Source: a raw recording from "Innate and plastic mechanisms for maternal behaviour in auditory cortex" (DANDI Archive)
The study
Virgin female mice can learn to retrieve isolated pups while co-housed with a mother and litter. The authors imaged excitatory or inhibitory neurons in the auditory cortex of female mice during pure tones, recorded pup calls and tempo-morphed calls, to ask how much of the cortex's sensitivity to pup calls is innate and how experience and oxytocin shape it.

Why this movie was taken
It is one of many recordings made to compare call responses across stages of experience. This C57BL/6 virgin had just begun to retrieve pups. Pup calls with altered intervals between syllables were played; sound times are not stored, so no frame can be tied to a sound. In vivo two-photon imaging of a calcium indicator (not named) in excitatory neurons; a cell brightens as calcium rises with firing. One grey panel, scale not recorded, possibly rotated or mirrored. The clip runs 0 to 58.62 s, 230 frames about 0.26 s apart, from raw frames 512-745 of 820. A 5-frame running mean (1.3 s) and 1.1 px smoothing blur brief events; fine flicker is photon noise. Contrast is fixed; motion and bleaching are uncorrected, so whole-field shifts or focus changes can mimic activity. The clip was not chosen for its content and may be uneventful.

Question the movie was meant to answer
Do excitatory neurons in this field change brightness during the recording, and if so which cells, when, and singly or together?

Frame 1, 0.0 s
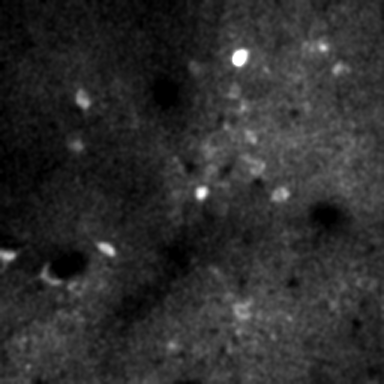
This is a layer of auditory cortex in a living virgin female mouse that has just begun retrieving pups. Its excitatory neurons, which receive sound-driven input from the thalamus and from each other, carry a calcium indicator. When a neuron fires, calcium enters through voltage-gated channels and the soma brightens, then fades over roughly a second or more as calcium is pumped out. The experiment probes whether these cells respond to pup calls with altered syllable intervals, and so how tightly they are tuned to call tempo after new experience.

At this moment most of the network gives only a dim baseline. Several somata form faint rings around darker centres, as expected when the indicator stays out of the nucleus, set in a diffuse glow that is probably dendrites and axons. Two compact cells are far brighter, one of them saturated. They could be firing, but steady brightness often means heavy indicator expression or an unhealthy, filled cell; one frame cannot decide. Blood vessels probably make the large dark holes and the oblique dark band, where blood absorbs light. The bright crescent hugging one hole may be a perivascular cell rather than a neuron. Transient rises from these baselines would be the evidence for activity.

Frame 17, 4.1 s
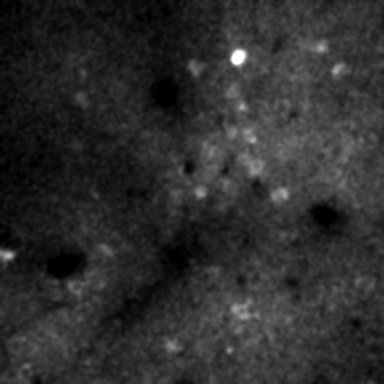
A scattered few cells are probably clearing calcium after firing that began before the clip, while two others still gain calcium. The two left-hand somata and the compact central cell dim first, largely within two seconds. The spindle-shaped cell beside the vessel fades a little later, mostly by 4.1 s. Pumps and exchangers removing calcium, along with slow indicator unbinding, could produce such staggered, seconds-long declines. Against this trend, the compact neuron near the upper right edge brightens to a brief peak near 1.8 s. The cell at the left edge peaks at about the same time, with a thin process, probably a neurite, running from it. Firing was therefore loosely overlapping rather than one synchronous volley, and its link to a call is unknown.

The central cell's fall weakens my earlier heavy-expression or filled-cell reading for it; the other very bright cell stays saturated, so its activity cannot be judged. The perivascular crescent brightens briefly around 0.5–1.3 s, then vanishes, which may be calcium in a cell or process against the vessel wall. The tissue slides slightly in the first second and could reshape the thinnest structures, but the ring-shaped neurons stay sharp, arguing against a large focus shift.

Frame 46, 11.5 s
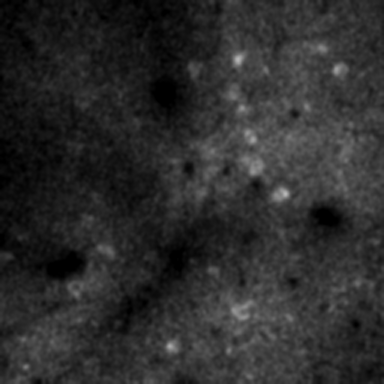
The brightest neuron is coming down from a high-calcium state, so it now looks active rather than just heavily labelled or filled, as I had first allowed. Its saturated core shrinks from about 4 s and is gone by about 7.9 s. The soma dims to roughly a third of its earlier brightness by 9.5 s, then holds a modest level above its neighbours. A decline this slow suggests that a strong burst left a large calcium load, with the indicator itself buffering the calcium, or that firing tapered off gradually. The ring-shaped neurons nearby stay fairly steady, so focus drift alone is unlikely, though a brief softening near 9 s may contribute.

The cell at the far left edge also fades, mostly by 7.7 s. On the opposite side, a spot much smaller than a soma appears at 6.7 s, peaks near 7.7 s and is almost gone by 9 s, probably calcium in a dendrite or axonal swelling. The spindle-shaped cell beside the left vessel, which was fading at the start, fires again: it rises from about 9 s, peaks near 10.2 s and is weak by 11.5 s. A fast rise and slower fall suit a spiking neuron. Activity is therefore sparse and staggered, with no shared volley.

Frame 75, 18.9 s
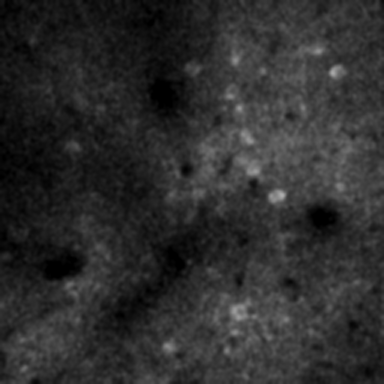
Single neurons fire in turn while most of the network stays near baseline. The compact soma near the lower edge brightens by 12.8 s, stays raised at 14.1 s and sinks back by 16.4 s. A second cell, at the upper end of the oblique vessel band, rises from almost nothing to a clear peak near 14.1 s, is much weaker at 15.4 s and almost gone by 16.4 s. A third, the lower of the two left somata that were dimming at the start, reappears at 17.7 s and is already fading at 18.9 s. Fast rise and a one-to-two-second decay fit brief spike bursts followed by calcium clearance, unlike the earlier slow decline.

The peaks are offset by seconds, and the bright cell near the right-hand vessel shows no clear transient, so no common volley is seen, though weaker shared input could go undetected. Sparse firing is typical of auditory cortex without anaesthesia: in awake rats, a sound drives high rates in under 5% of neurons at any instant (PMC2214813). Whether calls drove these cells cannot be told. The tissue shifts slightly, and the lower ring-shaped cell changes outline, probably a small focus change rather than firing.

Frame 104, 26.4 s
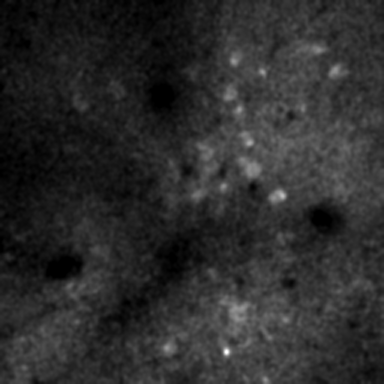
The sparse, one-at-a-time firing continues, now also within the central cluster. The small soma at the upper end of the oblique vessel band that peaked near 14.1 s fires again. It rises by 20.2 s, peaks near 21 s, has lost about half its rise by 22.5 s and is nearly gone by 25.1 s. As it wanes, a neuron in the cluster brightens at 22.5 s, peaks near 23.6 s and is back close to baseline by 25.1 s, as expected from a short burst followed by calcium clearance. In the dim left region, the lower soma fades while the upper of the two left somata bright at the start peaks near 22.3 s and then weakens.

At 26.4 s a spot much smaller than a soma lights up intensely near the lower edge, and a fainter one appears in the cluster. The surrounding tissue keeps its sharpness as they appear, so brief calcium in dendrites or axonal swellings is likelier than focus. The bright neuron by the right-hand vessel stays fairly steady, so there is still no field-wide volley. Overlap between neighbours does not show shared input.

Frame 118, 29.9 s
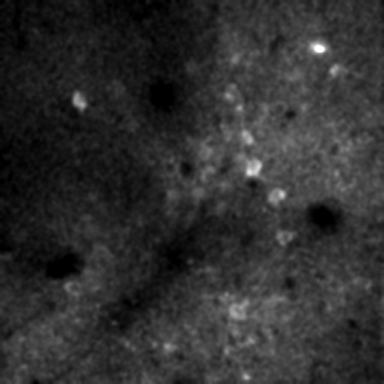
At least three widely spaced neurons now raise their calcium within about a second of each other, the closest this network has come to firing together. After the small spot near the lower edge disappears by 27.6 s, the field is quiet. The upper soma in the dim left region, bright at the start, then rises from 28.7 s and stays bright. The compact cell near the upper right edge climbs steeply to saturation by 29.9 s, and a neuron in the central cluster strengthens from 29.4 s. A ring-shaped neuron below the right-hand vessel, barely visible before, also begins to brighten by 29.9 s. A shared input, perhaps a sound or a change in arousal, could recruit such a scattered subset, but chance overlap is possible and frame averaging blurs the exact order.

The tissue moves a little as they rise, which could hint at movement of the animal. However, inactive structures keep their sharpness, so focus change explains little of these rises. Most neurons, including the one by the right-hand vessel, do not join, so this is not a field-wide volley.

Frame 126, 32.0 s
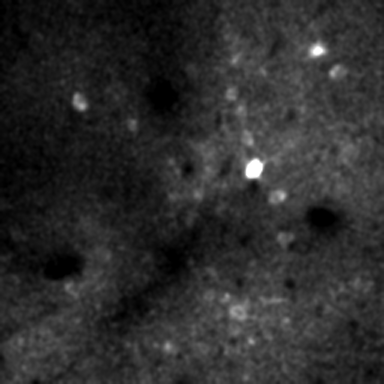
The central-cluster neuron that was strengthening at 29.9 s now fires hard, probably in a sustained burst. Its soma climbs from a visible ring to saturation by 30.7 s and stays there, so further changes are hidden. A thin process, probably a dendrite, emerges from it at 30.2 s, is clearest from 30.7 to 31.2 s and has almost faded by 32.0 s. Spikes travelling back into the dendrite could open its calcium channels. Calcium signals also rise and fall faster in dendrites than in the soma in visual cortex layer 5 neurons (PMC6974354). The tissue stays sharp here, so focus is an unlikely reason for the fade.

The upper right neuron stays near saturation and the left one stays raised, while a fainter soma nearby joins, peaking near 31.2 s. The ring-shaped neuron below the right-hand vessel fires too, peaking near 30.8 s and mostly faded by 32.0 s. Horizontal processes near the lower ring-shaped cell flare with it, and the diffuse glow of dendrites and axons rises by about a tenth. This favours a shared input reaching much of the neuropil, although only a few somata fire strongly.

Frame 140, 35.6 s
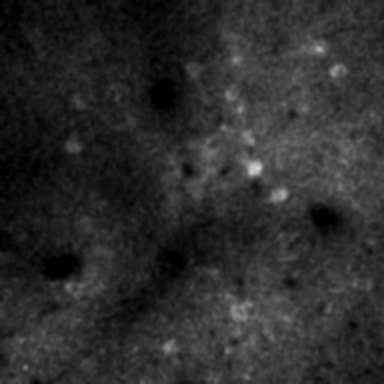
The cells that were active together are now clearing calcium, and no new burst of similar size replaces theirs. The left soma dims steadily from 32.0 s and is almost at baseline by 35.1 s, while its fainter neighbour has gone by about 33.3 s. The upper right neuron leaves saturation and sinks to a modest glow. The central neuron's saturated core shrinks from about 32.5 s and is gone by about 34.3 s, but the soma is still well above its earlier ring-like baseline at 35.6 s. Its later, longer decline probably reflects a larger calcium load or firing that continued longer; clipping hides when its fall began.

The ring-shaped neuron below the right-hand vessel completes its own clearance and returns to near invisibility by about 34 s. As these fade, a different soma in the dim left region emerges at 35.1–35.6 s, probably starting its own transient. A faint cell beside the upper vessel also appears from 34.3 s, a weak change that could be focus. The neuron by the right-hand vessel and the upper right ring-shaped cell stay visible, so a focus shift alone cannot explain the large declines. The overlapping episode has ended without large somatic responses across the wider network.

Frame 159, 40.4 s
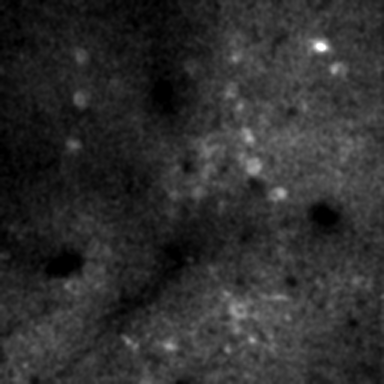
After a quiet few seconds, the upper right neuron fires again: it stays at a modest glow through 39.7 s, then saturates by 40.4 s. This steep rise suggests a fresh spike burst. Two faint somata in the dim left region strengthen at the same moment. One, the left soma of the 30 s episode, had a small transient near 37–38 s; the other was barely detectable before.

As in the episode near 30 s, the upper right neuron rises alongside left-region cells, and a horizontal process near the lower ring-shaped cell brightens again. A recurring shared input could explain this, but two episodes are little evidence. The tissue shifts slightly as small structures near the lower edge appear. The shift could be movement of the animal linked to arousal, and it may add to the weakest changes. A shift of similar size near 9.5 s left the process dim, so movement alone does not explain its return.

Earlier, the third left soma peaks around 36.3–37.1 s and slowly fades, a separate transient. The central neuron finishes most of its calcium clearance by about 37.1 s and then levels off, while its neighbour by the right-hand vessel stays steady.

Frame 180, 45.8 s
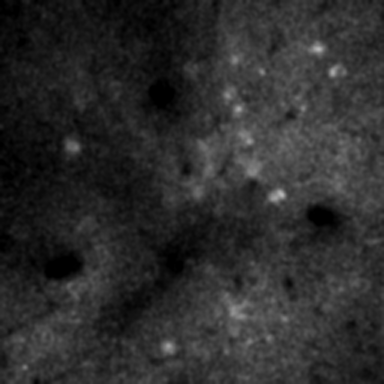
The network returns to staggered firing: the upper right neuron clears its calcium while a left-region neuron starts a separate transient. The upper right cell peaks near 41.2 s. Its saturated core then shrinks to nothing by about 43.5 s, and it fades to a modest glow by 45.8 s. The two left somata that rose with it also fade, the upper one largely by 42.2 s and the other by about 45 s. The lowest left soma, the one that peaked near 37 s, is almost invisible around 41.5 s, climbs to a peak near 43.2 s and then slowly dims, as expected from a new spike burst followed by calcium clearance. Its rise after the others had begun to fall argues against one shared volley for all these cells.

Fine structures near the lower edge flare at 41.0–41.7 s and are mostly gone by 42.5 s. The rest of the tissue keeps its sharpness, so brief calcium in dendrites or axonal swellings is more likely than focus, although a small shift has just occurred. The central neuron's slight late dimming comes with softened outlines, so it is probably focus.

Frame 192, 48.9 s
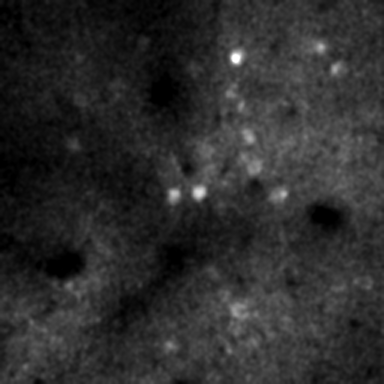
Two neighbouring neurons at the upper end of the oblique vessel band fire nearly together, and a third, near the top of the field, follows about a second later. The right-hand member of the pair begins to rise at 46.8 s; the left is barely visible then but bright by 47.4 s. The left peaks near 47.9 s and is already clearing calcium at 48.9 s, while its partner stays high, probably because it keeps spiking or took on a larger load. The upper neuron climbs from a weak glow at 47.4 s to saturation by 48.4 s.

Shared local input or a direct connection could link the pair, but frame averaging hides who leads and one coincidence proves neither. The right-hand member is the compact central cell that was bright at the start. It and the upper neuron were therefore both high at 0 s and now become active together again, but the left member was dim then. The soma that fired near 14 and 20 s lies next to them and stays quiet. Meanwhile, the lowest left soma finishes its decline by about 47.9 s. The upper right neuron stays at a modest glow, so this event lacks the cells of the two earlier overlapping episodes. Slight focus change may explain the softer outlines, but not three compact rises.

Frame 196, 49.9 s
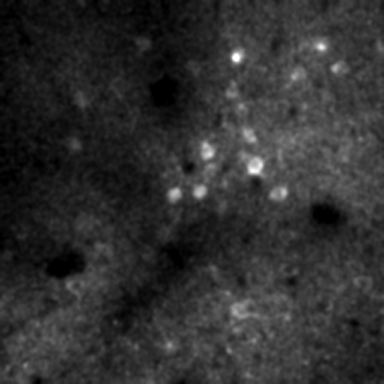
Activity is spreading through the upper half of this field, as more neurons start to fire before those recruited earlier have cleared their calcium. In the central cluster, the neuron nearest the bright pair rises from a blur at 48.9 s to a distinct soma by 49.4 s. Its neighbour above the small vessel starts slightly later, climbing steeply from 49.4 s into a bright ring, as expected when calcium rises around a nucleus that excludes the indicator. A third soma emerges near the upper right neuron at 49.7 s, and that neuron brightens modestly.

Recurrent excitation, successive sounds or raised arousal could produce such staggered recruitment; averaging blurs the onsets too much to show who drives whom. The upper neuron stays saturated and the pair's right member dims, but its left member holds, so the clearance I described there has stalled. Rings near the lower vessels sharpen, so focus probably adds to the weaker rises, but not to the whole of the two large cluster responses.

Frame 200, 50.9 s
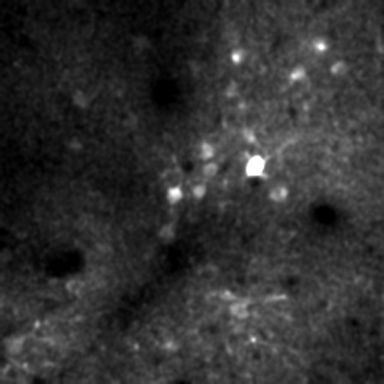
The neuron above the small vessel now fires hard, probably in a sustained burst. Its bright ring fills to saturation by 50.4 s, and a thin process, probably a dendrite, appears toward the upper right at that moment and stays visible. This is the central neuron that did the same near 30 s, so its calcium again seems to rise in the dendrite as well as the soma, as back-propagating spikes could produce. Clipping hides any later change in the soma.

The pair now diverges: the left member gains calcium again by 50.7–50.9 s, which suggests renewed spiking, while its partner keeps dimming. The third soma near the upper right neuron strengthens steadily, and the upper neuron begins to fade.

The horizontal process near the lower ring-shaped cell brightens from 50.4 s, as in both earlier overlapping episodes, and the diffuse glow of dendrites and axons rises by about a tenth in the active upper part of the field. Shared input could explain this. The tissue is also displaced slightly, so movement linked to arousal may accompany the input. In another recording of this same field, the process flares while the tissue is still, so movement is not needed to reveal it.

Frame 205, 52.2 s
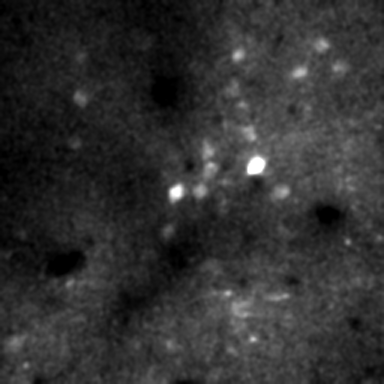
Activity in the upper field stops spreading and begins to subside, although two strongly recruited neurons still hold high calcium. The central neuron stays saturated while its thin process, still clear at 51.2 s, weakens from 51.5 s and is almost gone by 52.0 s. The same order appeared near 30–32 s, when the tissue was sharp. Faster calcium clearance in a thin dendrite than in the soma could therefore explain it. This time fine structures and rings soften across the field from about 51.5 s, so a focus change probably contributes, and clipping would hide an early somatic fall.

The left member of the pair climbs into saturation from about 51.0 s and stays there, suggesting continued firing, while its partner levels off. The upper and upper right neurons dim steadily, as expected of calcium clearance after their bursts. In the dim left region, the soma that joined the episodes near 30 and 40 s brightens modestly from about 51.5 s, perhaps a weak transient of its own. The network is thus returning to unsynchronised timing rather than shutting off together.

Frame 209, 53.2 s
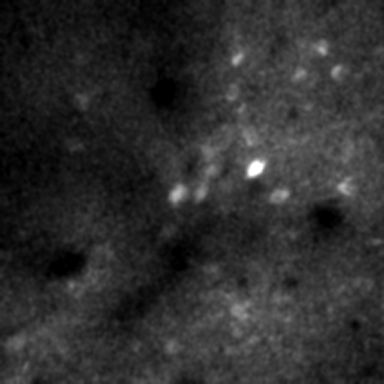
The burst that recruited the upper field is winding down, and most participating neurons now appear to be clearing calcium. The left member of the pair stays near saturation until about 52.7 s, then falls steeply to 53.2 s, which suggests its renewed spiking has ended. One upper right soma holds until about 52.5 s before fading, and the modest left-region transient is nearly gone. The central neuron is still clipped, but its saturated area shrinks, perhaps as its larger calcium load starts to fall, although lost focus could also shrink it.

The tissue makes its largest shift of the clip: somata move together, and several change outline or become rings, so a focus change probably exaggerates these declines. The horizontal processes and fine spots near the lower ring-shaped cell disappear as focus is lost. They had begun to dim before the sharpest loss, and near 31 s they flared and faded while the tissue stayed sharp, so calcium remains the better explanation for their repeated brightening. A V-shaped structure beside the right-hand vessel emerges from 52.5 s and brightens; it could be a cell raising calcium, but may simply have entered the focal plane.

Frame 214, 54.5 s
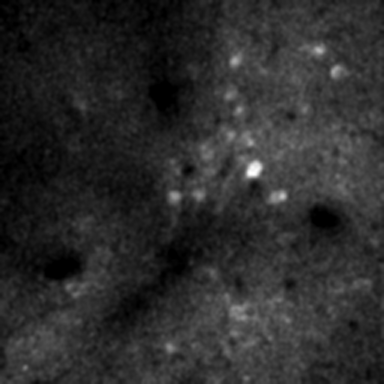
The central neuron is starting to clear its large calcium load, and the rest of the recruited group keeps settling. Its clipped core shrinks from 54.0 s and is almost gone by 54.5 s, when the soma regains internal detail. It is the last to come down, as it was after the burst near 30 s, which suggests a larger load or longer firing. The left member of the pair falls quickly until about 53.8 s and then levels close to its partner's brightness. One soma in the upper right group is nearly gone by 53.8 s, while its two neighbours hold.

The V-shaped structure beside the right-hand vessel fades from 53.5 s and is almost gone by 54.5 s. It was brightest while the tissue was out of register and faded as the plane recovered, so it probably passed through the focal plane, although a brief transient remains possible. By about 53.8 s the tissue is as sharp as before the shift, yet the recruited somata stay dimmer than during the burst. Most of their decline therefore reflects falling calcium rather than lost focus. No clear new burst begins.

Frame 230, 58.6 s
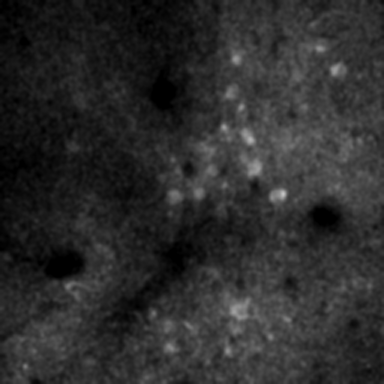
The central neuron completes most of its calcium clearance, dimming steadily from 54.5 s to about 57.3 s and then levelling off as a textured soma, much as after its burst near 30 s. As it falls, a separate, very local signal arises in the cluster. A spot smaller than a soma appears at the edge of a faint ring-shaped neuron at 55.8 s, saturates from about 56.1 to 57.5 s and is fading fast by 58.6 s. Its size suggests calcium in a dendrite or axonal swelling, not necessarily belonging to that neuron. A fainter small spot nearer the vessel band rises with it. The third soma of the recent burst, between the upper and upper right cells, fires again more weakly: it rises from 56 s, peaks near 57 s and has mostly faded by 58.6 s.

Fine processes sharpen near the lower edge from 57.3 s and may reflect small focus changes, but the spot's large rise and fall within steady surroundings favours real activity. Over the clip, excitatory neurons fire singly or in a few overlapping groups, some with a modest rise in the surrounding neuropil, but never as a field-wide somatic volley; whether calls drove them remains unknown.

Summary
Auditory cortical excitatory neurons admit calcium when they spike, so their somata brighten, then dim over seconds as calcium is cleared. In this female, which had just begun retrieving pups, a few cells were already dimming at the start, and the brightest upper neuron lost most of its signal by about 9.5 s. From 12 to 26 s, single neurons mostly fired in turn. Near 29–33 s, upper right, central, left-region and lower right cells overlapped, the central neuron saturated, and the surrounding neuropil brightened by about a tenth. The upper right cell fired again at 40.4 s alongside weaker left-region rises, and a separate left cell peaked near 43 s. The largest episode ran from 47 to 54 s: a neighbouring pair rose first, then the upper neuron, then the central neuron and others. Its last strong cell, the central neuron, settled by about 57.3 s, while a subcellular spot flared at 55.8–57.6 s. Many cells, including the one by the right-hand vessel, stayed fairly steady throughout.

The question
Yes, some excitatory neurons change brightness, mostly singly or in small, loosely overlapping groups, never as a field-wide volley of somata. The clearest are the upper neuron (bright at 0 s, again at 48.4 s), the upper right neuron (29.9, 40.4 s), the central neuron (saturated 30.2–34.0 and 50.2–54.5 s) and the pair beside the oblique vessel (from 46.8 s), whose right member was also bright at 0 s. Comparing 26.4, 40.4 and 50.9 s shows different subsets active while neighbours hold. The movie answers clearly that cells change, but only partly when and how jointly: averaging blurs onsets, clipping hides peaks, and focus confounds weak changes, chiefly near 9 and 52–53 s. It cannot tell whether calls drove any response.

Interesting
1. The same neurons recur: the upper right cell peaks near 31, 41 and, modestly, 51 s; the central cell joins the first and last. Horizontal processes in the lower field flare in all three. Onsets across the field recur about 10 s apart somewhat more than chance alignment predicts, but over few cycles. This could reflect periodic sound, a slow network rhythm or arousal, since small tissue movements come with the episodes. Recurrence is sure, rhythm is tentative. Test: align motion-corrected traces with sound times and silent trials, and track arousal.

2. Both large central bursts come with a thin process, probably a dendrite, that fades before the soma leaves saturation. Strong bursts may invade dendrites, where calcium signals are faster than in the soma (shown in visual cortex layer 5 neurons, PMC6974354). The first burst happened in steady focus, the second during a focus shift. Confidence is moderate, since clipping hides the soma's early fall. Test: fast, unclipped volumetric imaging with structural labelling.

3. Around the left vessel, a crescent, a spindle-shaped cell and a left-edge cell are all bright in the first seconds. The spindle cell fires again near 10.2 s, and it and the left-edge cell are active again in other recordings of this field, so both are probably neurons. The crescent does not visibly return here and could be a neurite or a vessel-associated cell. Their shared early brightness may be one input or coincidence. Confidence is low. Test: image in depth with vascular and cell-type markers, measuring vessel diameter.

